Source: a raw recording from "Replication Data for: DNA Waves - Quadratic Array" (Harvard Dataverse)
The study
Cell-free polymer biophysics, with no cells or enzymes. Solutions of purified, stained DNA are driven by pressure through a square array of fixed micropillars (pitch about 18 µm). DNA length, concentration, buffer and pressure vary between recordings.

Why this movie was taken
It is one condition in a pressure series: 5 kbp DNA, 422 ng/µL, 5x TE with beta-mercaptoethanol (inferred 3%), nominally 10 mbar, the lowest of the five listed here (10 to 2000 mbar). When pressure was switched on or off, and the flow direction along the channel, are not recorded. Single-panel widefield fluorescence, 10x, mid-array (inferred). Grey is DNA-bound dye (YOYO-1 per the paper); brightness roughly follows local DNA amount and illumination. Pillars and walls are dark. Single molecules are not resolved. About 1.60 µm/pixel (inferred). 225 frames, 42.1 ms apart, 25.26 to 34.69 s of a 60 s recording; exposure 19 ms, pairs of raw frames averaged. Fluid can pass several pillars between frames. Contrast is fixed within this movie (gamma 0.8), so brightness is not comparable with other movies. It was not selected for its content and may be uneventful.

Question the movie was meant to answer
At this pressure, how is DNA fluorescence distributed among the pillars, and does that distribution change over time?

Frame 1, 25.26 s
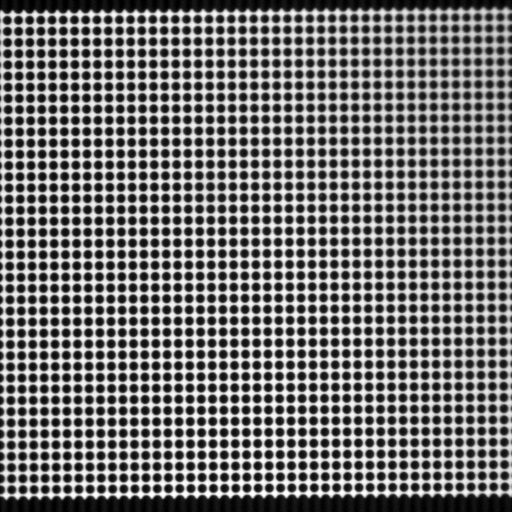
The system is a crowded solution of 5 kbp DNA coils, made visible by intercalated YOYO-1 and pushed by pressure through a square lattice of fixed pillars. Each molecule is about 1.7 µm long if fully stretched but probably coils to a few tenths of a micrometre, far smaller than the gaps. At 422 ng/µL, I estimate that neighbouring coils modestly overlap, so they can interact and make the liquid somewhat elastic. Flow between pillars shears and stretches coils, while thermal motion recoils them, probably within tens of milliseconds for DNA this short. In other work, long, concentrated DNA driven fast enough through pillar arrays builds elastic stress and can gather into uneven zones or waves. This recording asks whether short DNA does so at the lowest pressure of the series.

At present the DNA appears evenly spread: it fills the spaces around the pillars with no bands, depleted patches or bright build-up on one side of the pillars. Fluorescence is strongest where four pillars leave the widest opening, as expected from geometry and blur. The gentle dimming and softening toward one upper corner is more likely uneven illumination and focus than lower DNA concentration. A single frame cannot show whether the solution is flowing, because evenly stained liquid looks the same moving or still.

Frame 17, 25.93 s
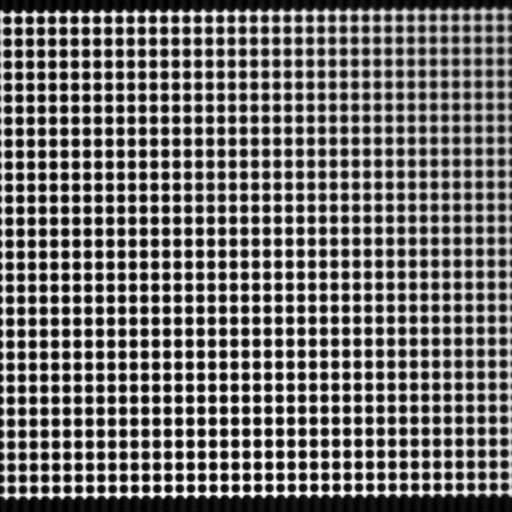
The DNA solution is flowing while its DNA stays evenly spread. A very faint grain in the YOYO-1 signal, about 0.2% of its brightness, moves along the lanes between pillar rows, parallel to the side walls and away from the dimmer, softer end of the view. It travels at about 70 µm/s, or roughly four pillar spacings per second. The grain is probably chance differences in how much DNA or dye each spot holds, and it marks the liquid's motion.

No band, depleted patch or one-sided build-up appears over these 0.67 s, in which the lane liquid passed two or three pillars. The interval is long compared with the tens of milliseconds I estimated for a 5 kbp coil to relax, so a fast elastic response had time to show itself, although slower build-up is not excluded. A coil this size probably diffuses only one or two micrometres in this time, too little to erase a band spanning several pillars. More likely, this flow deforms the coils too weakly, or they recoil too quickly, for stress to accumulate and redistribute DNA.

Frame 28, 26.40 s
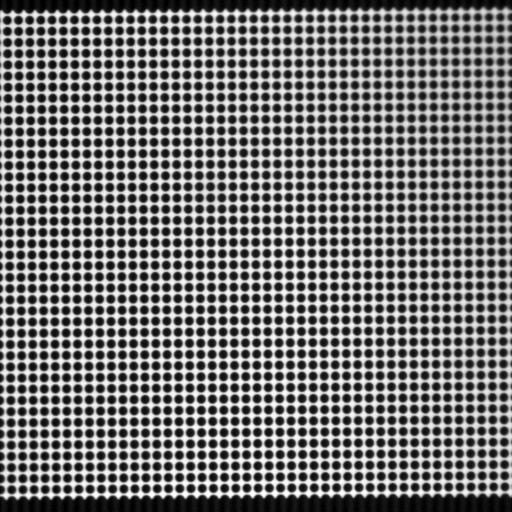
The DNA solution keeps flowing at the same speed, and its distribution did not visibly change over this 0.47 s. The faint YOYO-1 grain moves about 30 µm along the lanes, nearly two pillar spacings, while the coils still fill the gaps evenly and no band or depleted patch several pillars wide forms or passes, even briefly.

This weighs against strong concentration waves crossing this part of the array during the interval, though very faint ones could be lost in noise or in blur through the channel depth. It does not show that the coils are undeformed. They could stretch slightly in each gap and recoil before the next, leaving local DNA amount, and so YOYO-1 signal, unchanged. Because the pressure history is unknown, the unchanged pattern may be a long-settled state rather than a response that had only these moments to develop.

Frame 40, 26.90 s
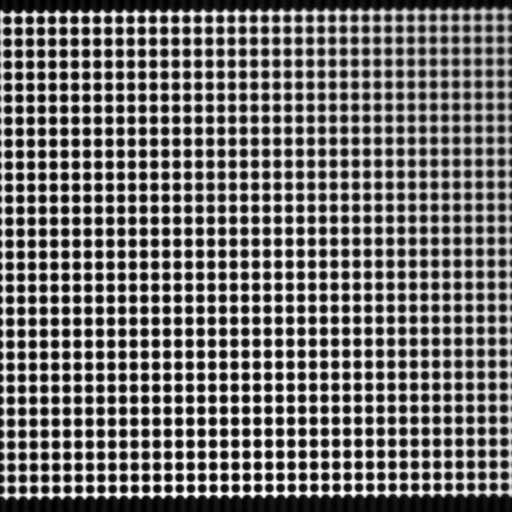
The DNA solution flows on at a steady speed, and the coils remain evenly distributed around the pillars over this 0.50 s. No band or depleted patch forms.

The YOYO-1 signal has also shown no obvious fading since the first frame, about 1.6 s ago. Flow supplies some fresh dye, but at about 70 µm/s it has carried lane liquid only about 110 µm, roughly an eighth of the view. Most DNA now in view has therefore been lit throughout, so replacement alone does not explain the steady brightness. The dye itself probably bleaches slowly under this light. Beta-mercaptoethanol, commonly added to stained DNA to slow bleaching and light-induced strand breaks, may help, but this movie has no comparison without it.

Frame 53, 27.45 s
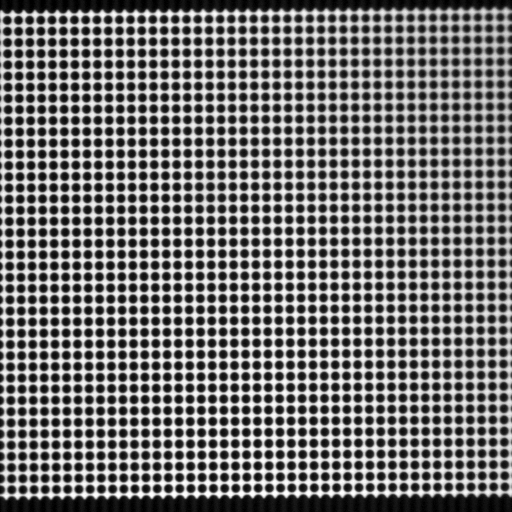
The DNA solution keeps flowing along the lanes without redistributing its DNA over this 0.55 s. The coils stay evenly spread through the pillar gaps, with no band, depleted patch or front forming or passing, so the uniform state now spans about 2.2 s.

The DNA also still fills the array out to both side walls, with no visible depleted strip or bright build-up there. In other work, flowing polymer coils can drift away from walls because shear stretches them and the wall alters the flow around them. For coils this small and probably near-relaxed, any such layer would likely be about a micrometre or less, too thin to resolve at this magnification. The even YOYO-1 signal therefore argues against wide sideways sorting of DNA across the channel in this slow flow, but cannot exclude thin depletion at walls or pillar surfaces.

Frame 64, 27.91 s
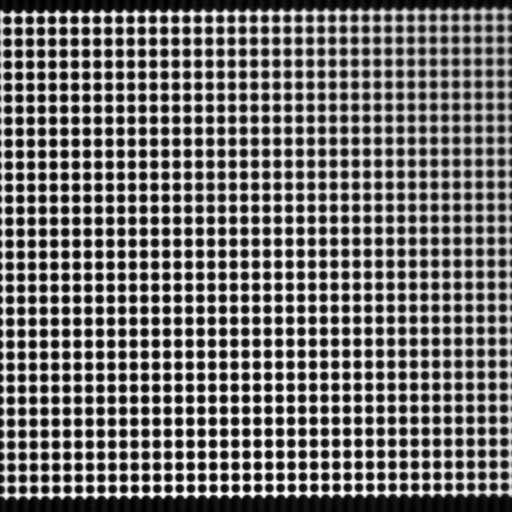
The DNA solution keeps flowing, and the coils remain evenly spread between the pillars over this 0.46 s. The uniform state now spans about 2.7 s.

The DNA also appears to stay dissolved. No bright clumps travel through the gaps or lodge between pillars, and no bright rims build up on pillar surfaces, as large aggregates or heavy sticking would probably produce. This fits the chemistry: DNA backbones are negatively charged and repel one another, and 5x TE supplies mostly singly charged buffer ions, which weaken that repulsion without normally condensing DNA. The coils can therefore crowd and modestly overlap without collapsing together. Clusters of a few molecules, or a thin adsorbed layer, would be lost in the blur and bright background. The moving YOYO-1 grain is far too faint for aggregates and more likely reflects chance variation among coils or their dye.

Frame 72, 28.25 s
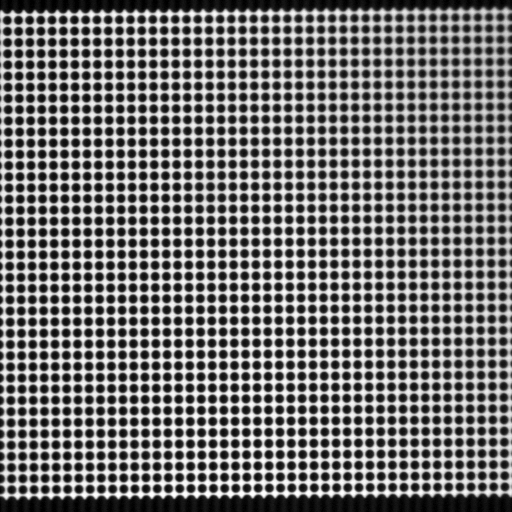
The DNA solution keeps flowing without gathering its DNA over this 0.34 s, and the uniform state now spans about 3.0 s. Even toward the dimmer, softer end, from which the liquid arrives, no band or depleted patch forms or moves through.

Besides recoiling quickly, overlapping coils also resist being gathered. Packing them closer raises the local osmotic pressure, partly from the counterions held around each charged chain, and this tends to push DNA back toward even spacing. In other polymer solutions, flow builds concentrated zones only when elastic stress from stretched chains outweighs that resistance. At about 70 µm/s, the flow here is probably too gentle, and the 5 kbp chains too short, to reach that balance, although these frames do not measure the stress itself.

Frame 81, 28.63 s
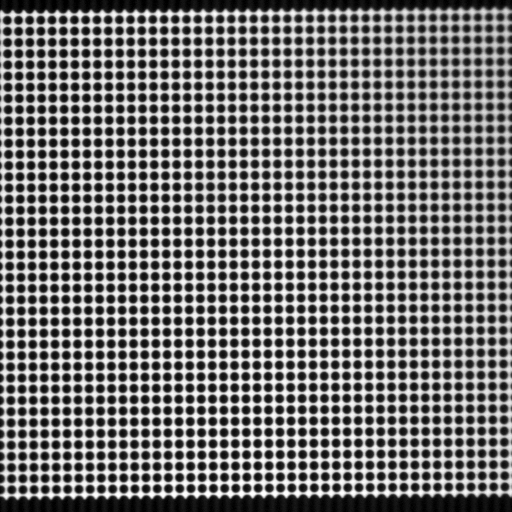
The DNA travels with its flowing solvent, and its distribution did not visibly change over this 0.38 s. No band or depleted patch forms or passes, and the uniform state now spans about 3.4 s.

Squeezing the liquid through narrow gaps would not by itself concentrate DNA. Water is practically incompressible, so it speeds up in a gap and slows in the wider openings, and coils carried along with it keep the same number per volume throughout. To form zones, DNA must move relative to its solvent, for example by drifting across streamlines under elastic stress. The steady drift of faint YOYO-1 grain within an otherwise even field suggests that, at the scale of several pillars, the DNA and its solvent are not separating measurably. Coils riding passively in slow flow would behave this way.

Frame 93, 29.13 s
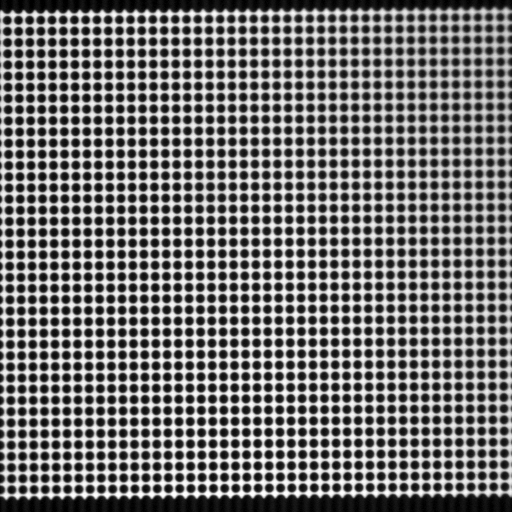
The DNA solution keeps flowing at about 70 µm/s in the lanes, and the coils remain evenly spread over this 0.50 s. No band or depleted patch forms, and the uniform state now spans about 3.9 s.

That speed can be set against the recoil time. A relaxation time of 1.43 s has been measured for 48.5 kbp DNA in similar work (PMC10893274). Scaling it down gives a few tens of milliseconds for 5 kbp chains, while other data suggest only a few. Passing about four pillars per second, a coil therefore has roughly 260 ms between pillars, several times its recoil time or more. The ratio of recoil time to passage time is about 0.2 or less, whereas waves of 48.5 kbp DNA in triangular-pillar arrays needed a ratio near 100 or more (PMC10603618). Shear close to pillar surfaces could still deform some coils modestly, but stress should relax before it links one pillar to the next.

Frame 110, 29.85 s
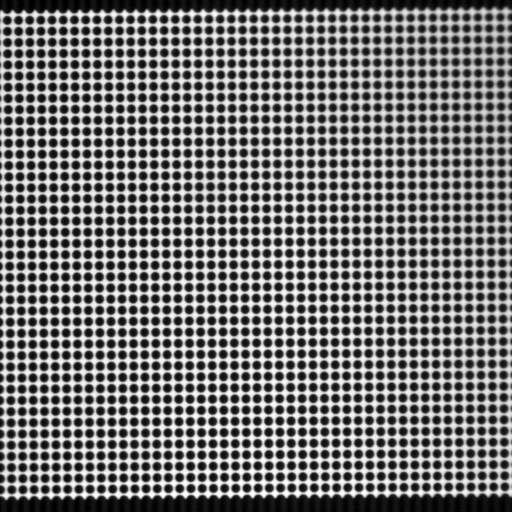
The flowing DNA remains evenly spread between the pillars over this 0.72 s, with no band or depleted patch forming or passing. The uniform state now spans about 4.6 s.

Overlapping coils need not be entangled. Overlap concentrations calculated for similar DNA (PMC9611613, scaled to this length) put this solution at roughly one to three times the concentration at which 5 kbp coils begin to touch. In DNA solutions, entangled motion set in only above about six times that threshold (PMC6432451). These short chains can therefore probably slide apart and recoil almost individually, so any stress raised in one gap would largely fade before it could link neighbouring gaps into a coordinated pattern. The even YOYO-1 signal fits this picture but does not test it, because flow this slow might leave even a more entangled solution uniform.

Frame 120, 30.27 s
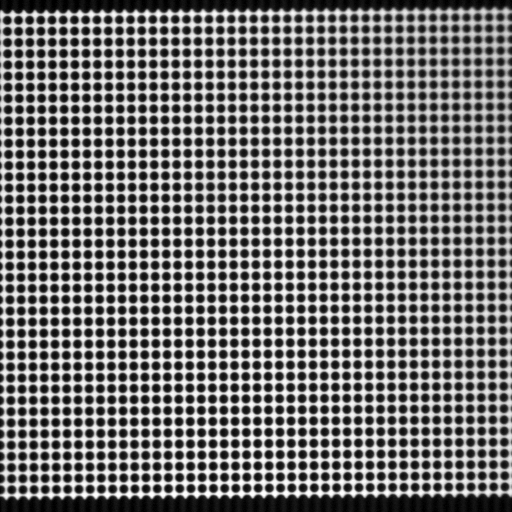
The flowing DNA remains evenly spread between the pillars over this 0.42 s, with no band or depleted patch forming or passing. The uniform state now spans about 5.0 s.

The evenness says more about the DNA upstream than about events here long ago. By my estimate, a 5 kbp coil diffuses only about one pillar spacing in a minute or so, so diffusion would need many minutes to smooth a band several pillars wide, though osmotic repulsion between overlapping coils could speed this up somewhat. Flow is far quicker: at about 70 µm/s it clears the lanes across this view in about 12 s. It could therefore have carried an older pattern away. The YOYO-1 signal shows instead that DNA now arriving through the upstream pillars is already uniform.

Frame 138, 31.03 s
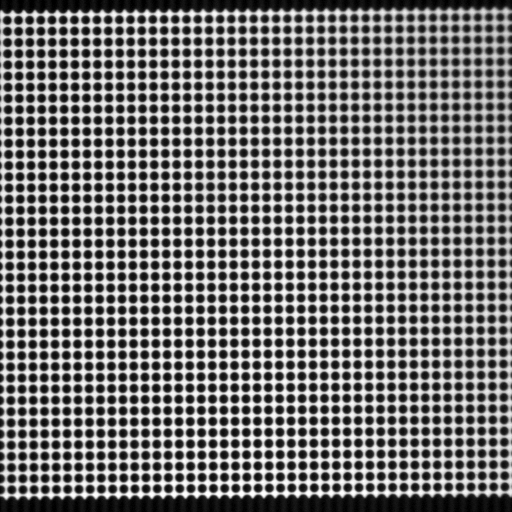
The DNA solution keeps flowing slowly, and the coils remain evenly spread over this 0.76 s. No band or depleted patch forms or passes, and the uniform state now spans about 5.8 s.

The coils themselves probably help keep the flow gentle. Polymer coils thicken their solvent most when they are relaxed, because stretched and aligned chains slip past one another more easily. At this modest overlap I would guess a viscosity a few times that of water, so a small pressure would drive the liquid more slowly than it would plain buffer. Ten millibar is only the weight of about 10 cm of water, so a stray difference in reservoir levels could matter. It does not seem to dominate: in the 20 mbar recording of this series, the same kind of YOYO-1 grain moves about twice as fast, as expected if the applied pressure drives the flow and viscosity changes little.

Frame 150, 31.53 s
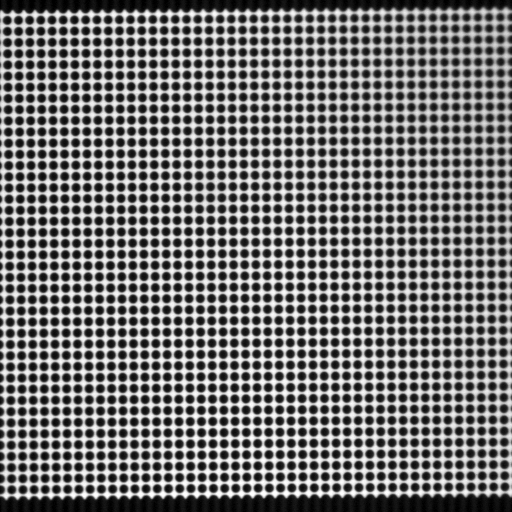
The flowing DNA remains evenly spread over this 0.50 s, with no band or depleted patch forming or passing. The uniform state now spans about 6.3 s.

The dye need not be shared equally among the molecules. YOYO-1 sits between base pairs and shines far more brightly there than when free, so brightness depends on how much dye each stretch carries as well as on how much DNA is present. In other work, sparse YOYO-1 loads DNA unevenly from molecule to molecule (PMC3799460). Here each resolved spot probably averages thousands of coils, so such differences would mostly cancel, and the remainder may contribute to the faint moving grain. Each dye lengthens DNA by about half a nanometre (PMC3799460). At one dye per 50 base pairs, a loading used in similar work (PMC10893274), that would be only about 3%, leaving the chains short and quick to recoil.

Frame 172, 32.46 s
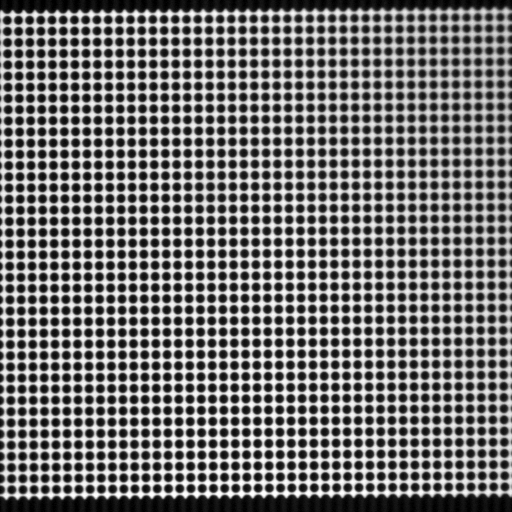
The DNA solution keeps flowing smoothly along the lanes, and the coils remain evenly spread over this 0.93 s. No band or depleted patch forms or passes, and the uniform state now spans about 7.2 s.

Turbulent stirring is not what keeps the DNA even. At this scale viscosity overwhelms inertia: at about 70 µm/s in gaps of a few micrometres, I estimate a Reynolds number below 0.001, so liquid should follow smooth paths around the pillars. Any unsteady flow or zoning would have to come from elastic stress in stretched chains. The faint YOYO-1 grain gives no sign of that: it advances straight along the lanes at an unchanged speed, without detectable sideways motion. At this speed DNA moves only about 3 µm during each averaged frame, so motion blur would not hide patches the size of a pillar spacing.

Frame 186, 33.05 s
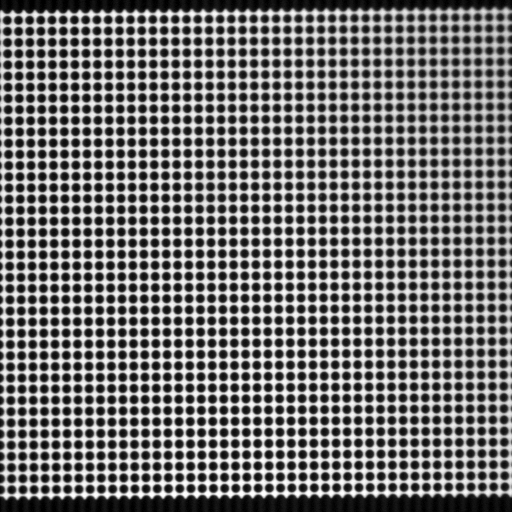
The DNA solution flows in the lanes while staying almost still in the sheltered gaps between successive pillars. The faint YOYO-1 grain moves down the lanes at about 70 µm/s but keeps its place in the shelters for a few tenths of a second. No broad band or depleted patch forms over this 0.59 s, and the uniform state now spans about 7.8 s.

The evenness therefore holds between moving and nearly stalled liquid. In other elastic polymer flows, sheltered regions can become depleted of DNA or hold vortices (PMC10603618). Here the shelters and lane gaps differ in brightness by less than about 1% where focus is sharp, so no strong exchange of DNA between them is apparent, although blur could hide a small difference. The method can show such sorting: in the 500 mbar recording of this series, shelters are about 13% brighter than lane gaps.

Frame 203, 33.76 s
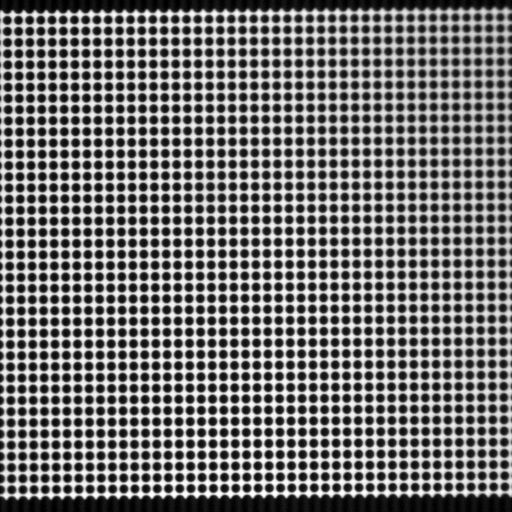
The flowing DNA remains evenly spread over this 0.71 s, with no band or depleted patch forming or passing. The uniform state now spans about 8.5 s.

How much DNA that sample represents follows from the speed. About 45 pillar spacings are in view, or roughly 0.8 mm. At about 70 µm/s, lane liquid has moved nearly 0.6 mm since the first frame, so about 70% of the lane liquid in view is new, while the sheltered liquid is replaced more slowly. Successive batches of DNA have thus crossed up to about 30 pillars here without being gathered into zones. Waves of longer DNA needed about 50 rows to form (PMC10893274), but this mid-array liquid has probably crossed many more upstream. The elapsed time is also probably at least a hundred recoil times for such short chains, so coils would keep little memory of earlier deformation.

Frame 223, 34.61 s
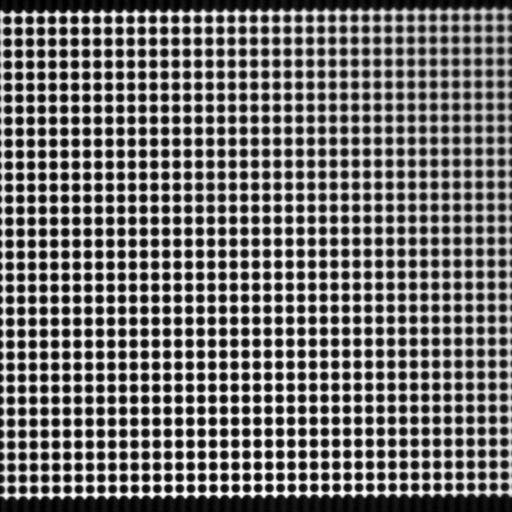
The DNA solution keeps flowing at an unchanged speed, and the coils remain evenly spread over this 0.85 s. No band or depleted patch forms or passes, and the uniform state now spans about 9.4 s.

For this window, then, 5 kbp DNA at nominally 10 mbar moves at about 70 µm/s along the lanes and stays evenly distributed at the scale of several pillars. The most economical explanation is that the flow is too slow to keep such short, quickly recoiling chains stretched, so elastic stress never becomes strong enough to move DNA relative to its solvent. Length may matter separately: in related work, DNA shorter than the row spacing formed no waves (PMC10893274), and this DNA is about a tenth of that spacing. Pressure does change the picture within this series, since DNA signal rises in the sheltered gaps at 500 and 2000 mbar. That supports slow flow as one reason for the evenness here, without separating speed from chain length.

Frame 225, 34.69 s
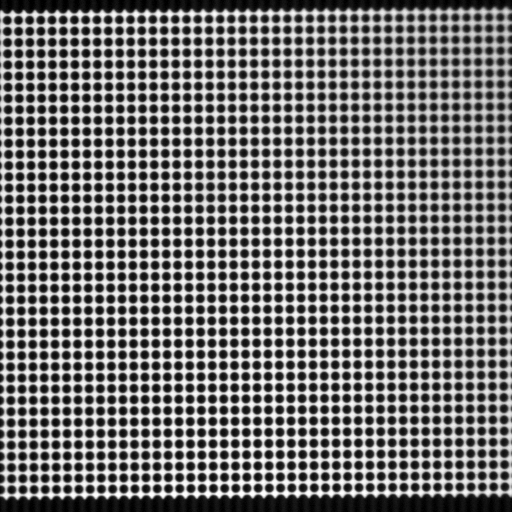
The DNA distribution did not visibly change over this last 0.08 s: the coils remain evenly spread between the pillars, with no band or depleted patch, and the recording ends with the uniform state spanning about 9.4 s.

So brief an interval adds little about slow build-up. At the speed seen throughout, lane liquid would advance about 6 µm, a third of a pillar spacing, while a coil would diffuse only about half a micrometre. It is probably at least one or two recoil times for a 5 kbp chain, so individual molecules could stretch and relax without altering the YOYO-1 pattern. An even distribution describes where the DNA is, not what shape its molecules take. The conclusion stands for this window: the solution flows, yet no zones several pillars wide form or pass, most simply because the flow is too gentle for elastic stress to gather such short chains. The unseen parts of the 60 s recording could differ.

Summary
The system is a solution of overlapping 5 kbp DNA coils, reported by bound YOYO-1, flowing through a lattice of fixed pillars. Flow through gaps can stretch the coils, while thermal motion recoils them, probably within a few to a few tens of milliseconds. In other work, longer DNA driven faster can store elastic stress, move relative to its solvent and gather into waves (PMC10893274). Osmotic pressure between coils opposes this.

Here the DNA was already evenly spread at 25.26 s, and remained so at 27.45, 29.85, 32.46 and 34.69 s. A very faint grain in the YOYO-1 signal, about 0.2%, moved steadily along the lanes, away from the dimmer end of the view, at about 70 µm/s or four pillar spacings per second. In the sheltered gaps between successive pillars the grain stayed almost in place. No band, depleted patch or front several pillars wide formed or passed. The dimmer end stayed put, which fits uneven illumination and focus better than less DNA.

The simplest explanation is that flow was too slow to keep such short, probably unentangled chains stretched, so stress faded before it could redistribute them. Flow is measured here; chain stretching is not.

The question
DNA fluorescence is distributed evenly among the pillars, repeating with the lattice and reaching both side walls, and this does not visibly change from 25.26 to 34.69 s. The first and last frames look alike, and those at 27.45, 29.85 and 32.46 s show the same state between them. Beyond the faint drifting grain, smoothed brightness changes locally by only about 0.1 to 0.4%. For patterns several pillars wide, the movie answers clearly within this window, during which about three quarters of the lane liquid in view was replaced. Smaller differences could be lost in noise or blur, and the rest of the 60 s is unseen. Why the DNA stays even remains an inference.

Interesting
The DNA has nearly the same brightness in moving lanes and nearly stalled shelters, within about 1% where focus is sharp. At 500 and 2000 mbar in this series, shelters are about 13 to 16% brighter than lane gaps there. I am fairly sure sorting is weak at 10 mbar, but unsure whether speed or chain length limits it. Longer DNA at this same speed would separate them.

The DNA solution moves about twice as fast at 20 mbar, judged by the same faint grain. Applied pressure, rather than a stray difference in reservoir levels, therefore probably drives most of the flow. I am fairly confident of the direction and rough speed, less of the mean through the channel depth. Tracer beads would check it.

The DNA shows no travelling clumps or growing bright rims on pillars, and no visible depleted strip at the walls. It probably stays dissolved without heavy sticking; small clusters and thin layers would be hidden. Rinsing with dye-free buffer and imaging the pillars would reveal adsorbed DNA.

YOYO-1 signal falls by only about 0.1% over 9.4 s. Part of that drop occurs across the whole view together, so it may be the lamp rather than bleaching. Fresh liquid entering and beta-mercaptoethanol may both limit fading; stopping the flow, with and without the reducing agent, would separate them.

